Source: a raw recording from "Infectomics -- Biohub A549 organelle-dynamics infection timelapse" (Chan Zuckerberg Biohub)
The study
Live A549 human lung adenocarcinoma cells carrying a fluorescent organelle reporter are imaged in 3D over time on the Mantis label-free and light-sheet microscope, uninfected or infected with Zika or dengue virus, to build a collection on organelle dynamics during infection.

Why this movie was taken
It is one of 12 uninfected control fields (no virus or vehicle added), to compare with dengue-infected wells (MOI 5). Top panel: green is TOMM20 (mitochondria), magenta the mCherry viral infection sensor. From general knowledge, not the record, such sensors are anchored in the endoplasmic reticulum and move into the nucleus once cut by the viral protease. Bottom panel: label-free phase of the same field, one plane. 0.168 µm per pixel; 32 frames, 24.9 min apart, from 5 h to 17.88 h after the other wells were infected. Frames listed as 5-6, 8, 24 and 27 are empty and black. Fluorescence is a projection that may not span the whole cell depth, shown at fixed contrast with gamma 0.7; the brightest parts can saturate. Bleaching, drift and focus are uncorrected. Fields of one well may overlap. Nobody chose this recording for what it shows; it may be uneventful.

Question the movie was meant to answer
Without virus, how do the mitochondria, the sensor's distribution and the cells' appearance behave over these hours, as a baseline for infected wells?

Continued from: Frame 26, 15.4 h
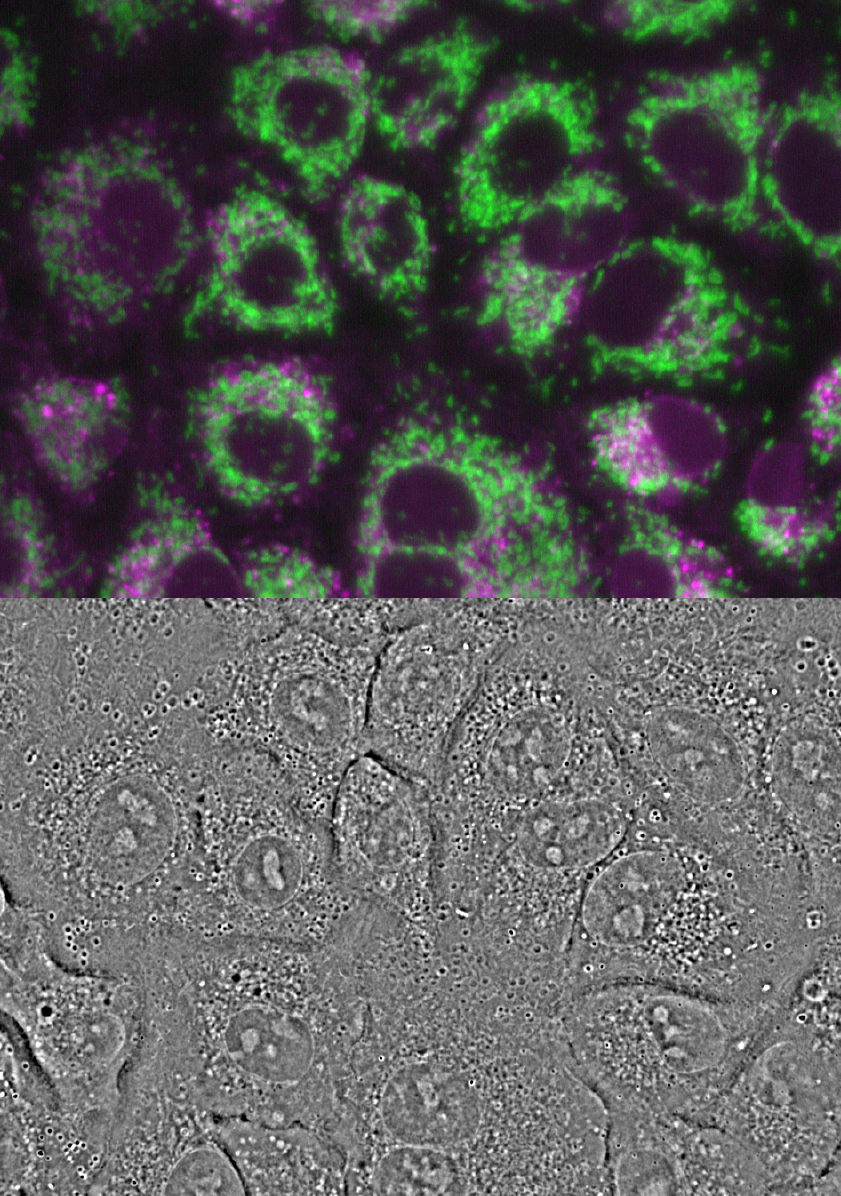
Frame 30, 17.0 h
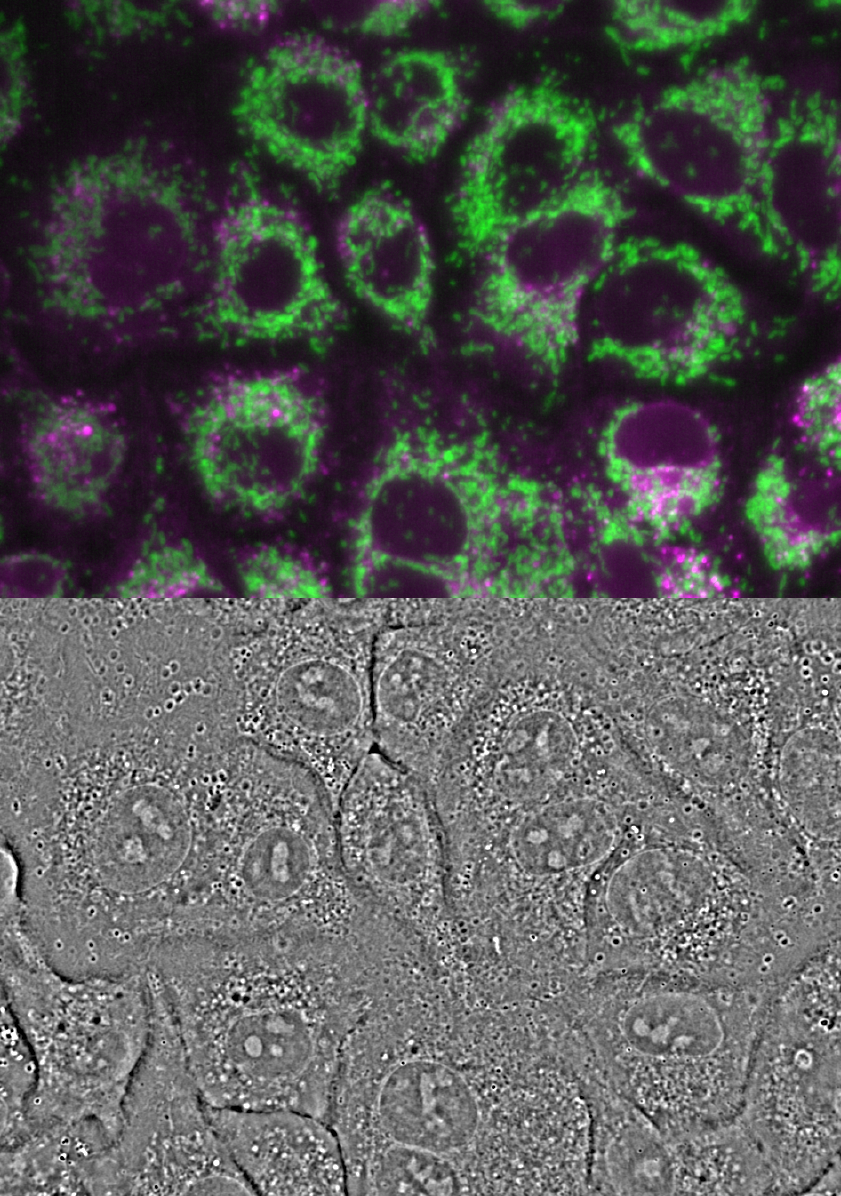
The newest left daughter is changing its internal axis as it settles into interphase. Its mitochondria and sensor-rich patch swing about 50° around the nucleus between 15.4 and 16.2 h, from the side away from its sister to a flank roughly at right angles to her, and turn only slightly further by 17.0 h, while the nucleus shifts the opposite way. The polarity it had after division was therefore temporary. The centrosome, Golgi and lysosomes have probably moved relative to the nucleus as the cell adapts to its neighbours, though rotation of the whole cell could contribute. By 17.0 h a thin mitochondrial rim also wraps the nucleus, and the right daughter's mitochondria extend up beside its own.

The left nucleus keeps its diffuse sensor signal, still about one and a half times its neighbours', more than three hours after division, so this is a stable uninfected difference rather than a brief after-effect of mitosis.

Elsewhere, distinct tubules and nucleus-overlying mitochondria reappear between 16.2 and 17.0 h, supporting focus as the cause of the earlier blur. No new division is seen, and the binucleate cell persists.

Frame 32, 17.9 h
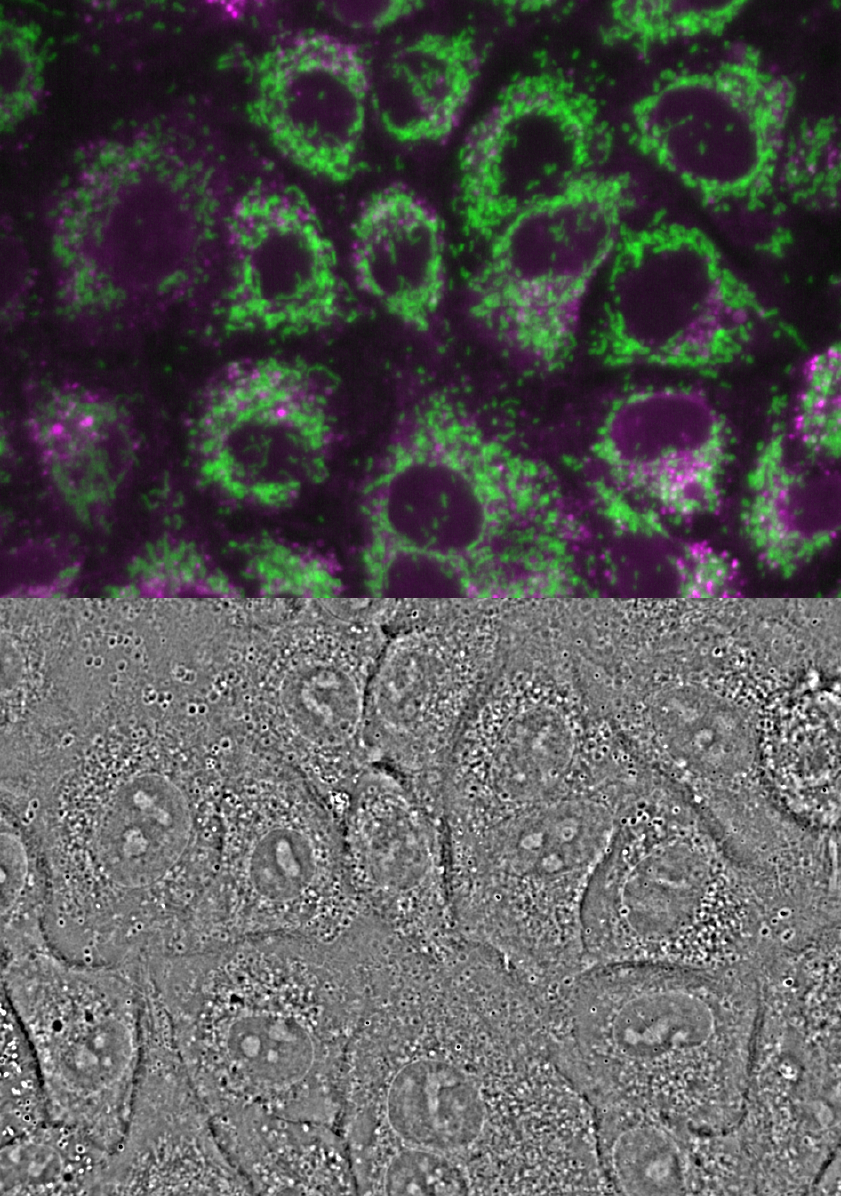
The layer is still cycling at the end of the recording: another cell, at the right edge beside the upper neighbours, appears to enter mitosis. It was flat with an outlined nucleus at 17.0 h, had drawn up into a tall cell by 17.5 h, and is more compact and round at 17.9 h, with thin retraction fibres below it and no daughters visible. Its dense TOMM20 network becomes sparse, dim pieces mixed with sensor puncta, as in the earlier mitotic cells. The cell is cut off by the field edge, so its stage cannot be read.

The neighbour below and to its left becomes more triangular and sends a thin strand of mitochondria outward, probably along microtubules in a stretching corner. The left daughter near the binucleate cell keeps its sensor patch below the nucleus, supporting a settled new axis, while its mitochondria spread further.

That daughter's nucleus keeps its modest diffuse sensor signal, and no other nucleus gains strong signal. In this uninfected field, migration, division and mitochondrial rearrangement are therefore all part of the baseline.

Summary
These A549 cells form a nearly confluent layer that keeps migrating and cycling. TOMM20-labelled mitochondria surround interphase nuclei as rods and tubules and rearrange as cells change shape. Three divisions yield visible daughters: one pair by 8.3 h, a second by 12.9 h from a cell round at 12.5 h, and a third by 13.7 h from a cell round at 13.3 h. Two cells cut off by the field edge round briefly (7.5 h; 9.6–10.4 h) and flatten again, and another draws up by 17.5 h and is round at 17.9 h.

Dividing cells leave retraction fibres over their old footprint. Their mitochondria become sparse, short pieces, probably through mitotic fission, though limited imaging depth contributes. Most daughters respread within about 25 minutes, but one crowded daughter took until about 15.4 h. Nucleoli and longer mitochondrial tubules return as cytoplasm spreads, and sensor puncta regroup beside the nucleus, in some daughters probably around the centrosome. The binucleate cell never divides while in view. No cell visibly dies.

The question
The movie answers the baseline question partly. Interphase mitochondria stay perinuclear, without sustained fragmentation or collapse; the blur near 15 h reversed by 17.0 h, consistent with focus. The sensor stays mostly in cytoplasmic puncta, with faint nuclear signal that differs two- to three-fold between cells but rises strongly in none. The brighter nuclei of one sister pair match their mother's before division, so weak nuclear signal needs neither virus nor mitosis. Phase shows outlined nuclei, nucleoli, migration and mitotic rounding, so rounding or dim mitochondria alone would not indicate infection.

In one dengue field of the same dataset at the same contrast, most sampled nuclei at 11.2 h were at least three times brighter than any sampled nucleus here at that time. Some were already bright at 5 h, so differences in expression may contribute. One control field with uncorrected bleaching and focus cannot set population rates or intensity thresholds.

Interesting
1. Sensor-rich patches gather roughly opposite the sister in three daughters of the first and third divisions, but the second pair's puncta first face each other. One patch swings to the flank of its nucleus, mostly by 16.2 h. Inherited centrosome polarity may be variable and reset by neighbours. I am confident of the positions but not of their cause. Centrosome, Golgi and lysosome markers with dynein inhibition would test it.

2. The third division's nuclei have raised sensor signal, about one and a half times their neighbours', lasting over four hours in the left daughter. Their mother had a similar excess from 5.0 h until she divided. This favours inherited expression or a standing pool of free sensor over leakage during mitosis. The inheritance is fairly clear; the source is unknown. Comparing a cleavage-resistant sensor with immunoblots, and tracking lineages in 3D, would separate these.

3. The binucleate cell remains undivided for almost 13 hours, and its bright puncta fade steadily: the area they cover falls about eight-fold from 8.3 to 15.4 h while puncta elsewhere barely change. Field-wide bleaching or defocus would not do this, so lysosomal turnover is possible, but the cell also drifts toward the field edge and may shift in depth. I am fairly sure it is binucleate, but unsure about arrest or turnover. Longer tracking with a cell-cycle reporter, DNA and membrane labels, a lysosome dye and a wider field would help.

